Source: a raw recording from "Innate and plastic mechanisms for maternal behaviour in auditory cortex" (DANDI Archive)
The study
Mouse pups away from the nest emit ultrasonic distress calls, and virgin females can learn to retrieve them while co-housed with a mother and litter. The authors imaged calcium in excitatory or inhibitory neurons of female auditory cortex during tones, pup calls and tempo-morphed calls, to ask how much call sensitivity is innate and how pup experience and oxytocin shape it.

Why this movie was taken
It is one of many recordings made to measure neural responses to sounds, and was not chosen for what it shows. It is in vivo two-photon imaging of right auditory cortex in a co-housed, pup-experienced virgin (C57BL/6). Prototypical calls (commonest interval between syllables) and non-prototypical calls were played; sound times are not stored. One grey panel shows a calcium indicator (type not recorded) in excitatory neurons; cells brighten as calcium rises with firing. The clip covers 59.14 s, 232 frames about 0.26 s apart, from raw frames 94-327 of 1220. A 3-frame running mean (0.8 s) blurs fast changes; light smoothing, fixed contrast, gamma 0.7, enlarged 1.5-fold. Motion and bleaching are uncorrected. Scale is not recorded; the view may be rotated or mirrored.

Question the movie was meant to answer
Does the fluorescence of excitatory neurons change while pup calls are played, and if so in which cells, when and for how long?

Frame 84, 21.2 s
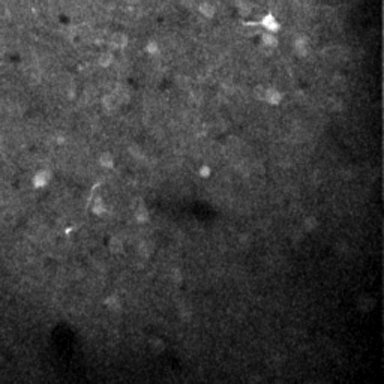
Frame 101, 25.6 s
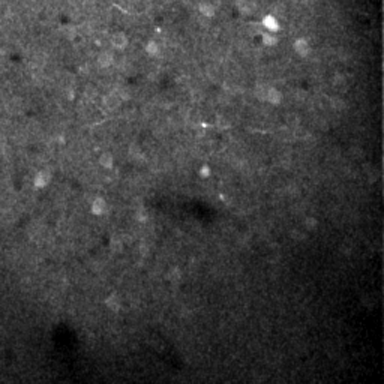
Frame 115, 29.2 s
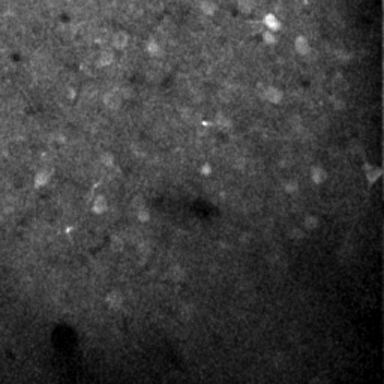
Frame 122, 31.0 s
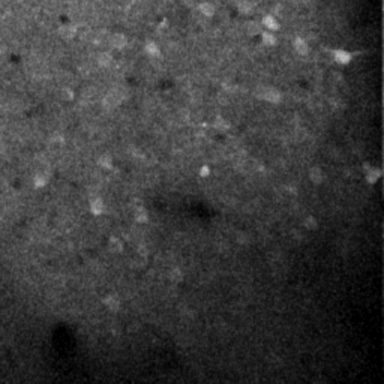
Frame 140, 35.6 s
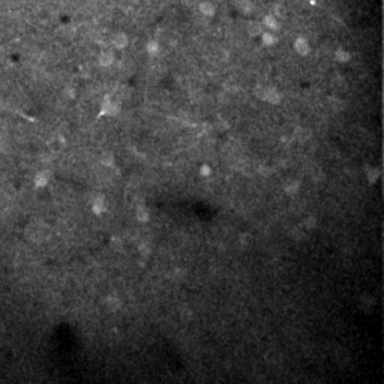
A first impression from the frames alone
A bright point rises before its hazy soma and outlasts it, the reverse of the other dendrites. The point is already bright at 25.3 to 25.6 s, when the soma is barely visible. Soma and horizontal process are strong at 26.9 s. The process is nearly gone by 28.7 s and the soma is weak, yet the point is still bright at 29.2 s, visible at 30.2 s and faint at 31.0 s. Elsewhere in this movie thin processes fade before somata. The point could be a thick dendrite sitting in focus while its soma lies out of the plane, a dendritic compartment with a local long calcium event that precedes somatic firing, or part of another neuron. Note 9 treated the late fading as expected, but faster clearance from thin processes does not predict it.

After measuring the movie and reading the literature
Early bright dot is probably an ordinary dendrite
A bright dot beside a dim, blurry nerve cell body lights up about a third of a second early and seems to stay lit longest, but its staying power comes mostly from being much brighter: measured against its own peak it fades sooner than the cell body, as dendrites normally do.

Two tests are missing and cannot be run here: a z-stack showing that the point joins this soma, and raw unclipped, unaveraged traces. One measurement came out for the reader: in the main event the point core does lead the soma, by about 1.2 frames or 0.3 s, with an interval clear of zero.

The visual sequence is real. Above a fixed brightness the point is lit at frames 99-122, the soma at 102-117, the process at 101-109. But the point is several times brighter and is clipped in frames 101-115. Dimmed to the soma's peak, its core is above that level at 101-116, nearly the soma's window. In rec_15980622 the same correction leaves a two-frame lead, while the point ends 16 frames before the soma.

Scaled to its own peak, the point does not outlast the soma: it falls to 20% in 12.7 frames (unclipped rim), the process in 7.0, the soma in 23.5. The order process, point, soma held in 2 of 2 events with a free decay. At the 50% level the clipped point and the neck do last longer than the soma (9.5 and 8.1 against 7.0 frames), the unclipped rim does not.

The early rise is not confined to the point. The process on the soma's far side starts in the same frame and also leads the soma, by about one frame. In the other two events the lead at 10-20% is not distinguishable from zero; the leads at 50% are, but come from clipped pixels.

All 3 of 3 large point events over two movies of one field include soma and process, and a neck is visible. Against a single cell: the point flashes weakly without the others once in each movie, and outside large events point and soma hardly correlate (0.21, 0.02). Another spot overlies the soma and fires separately, so overlaps occur.

Processing could have produced part of the finding: clipping flattens the point's top, which makes it look earlier and longer; the running mean blurs onsets over 0.8 s; a single plane makes an out-of-focus soma dim. The excerpt limits us to three events in one cell.

In print, slower rise and decay in soma than in dendrites is reported in mouse V1 (PMC6974354), and most dendritic transients coincide with global events (PMC6821494). The source paper could not be opened.

Conclusion, for this one cell: probably an ordinary whole-cell event seen through a bright dendrite and a dim soma (80%). That the dot is a thick dendrite, and the cause of the kinetic difference, are inferred. Interest is low.

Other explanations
1. Dendritic calcium event preceding somatic firing (about 7%). For: core lead of about 1.2 frames in 1 of 3 events; weak point-only flashes in each movie. Against: the far process leads too, so the early phase is not local to the point; at 10-20% the lead is not distinguishable from zero in the other 2 events (0.34 and 0.37 frames at 10%, intervals crossing zero); the 50% leads there (0.87, 0.54) exclude zero but come from clipped pixels.

2. Point belongs to another neuron (about 10%). For: a separate spot over the soma at (226,127) fires without the point's large signal (main f164-181; rec_15980622 f105-109, where the surrounding soma box also rises to 7.9 sd), so neurites overlap here; point-only flashes occur. Against: neck; 3 of 3 large events shared.

3. Local long event making the point outlast the soma (about 2%). Against: scaled late decay in 2 of 2 events.

4. Motion or focus shift (about 1%). Against: sub-pixel shifts, steady neighbouring cell.

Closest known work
Nearest: PMC6974354 (Francioni 2019, opened in part): in vivo GCaMP6s, layer 5, mouse V1; says rise and decay were slower in the soma than in dendrites, with high soma-dendrite coupling. Same order and coupling; differs in area, and in this movie's unknown indicator, cell layer and slower sampling. Nothing of substance is left as new.
PMC6821494 (Kerlin 2019, opened in part): most dendritic transients coincide with global events, independent ones are rare; decay times differ between soma and dendrite.
PMC6664352 (review, opened in part): somatic decay expected about 1.5 times the proximal dendrite's, from larger volume.
PMC9795003 (opened in part): cultured hippocampal neurons, calcium develops faster in dendrites.

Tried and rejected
Undoing the 3-frame mean: noise accumulated, no ordering finer than about a frame. Half-decay of the point core: clipped, so unclipped rim and lower levels preferred. Central soma box excluded because another spot fires there, but the remaining soma box still picks up some of that spot (7.9 sd at f105-109 of rec_15980622). First event of rec_15980622 not used for decay because a second starts before it ends. Low-pass model: soma as filtered point gave r 0.96 against 0.94 unfiltered in the main movie, a slight gain, with different time constants in the two movies (1.5 and 8 frames), so weak evidence. Control dendrites: two of three control somata clipped; in the one unclipped pair the dendrite reached 15% two frames before its soma, 50% in the same frame, and fell to half in 3 frames against 6.

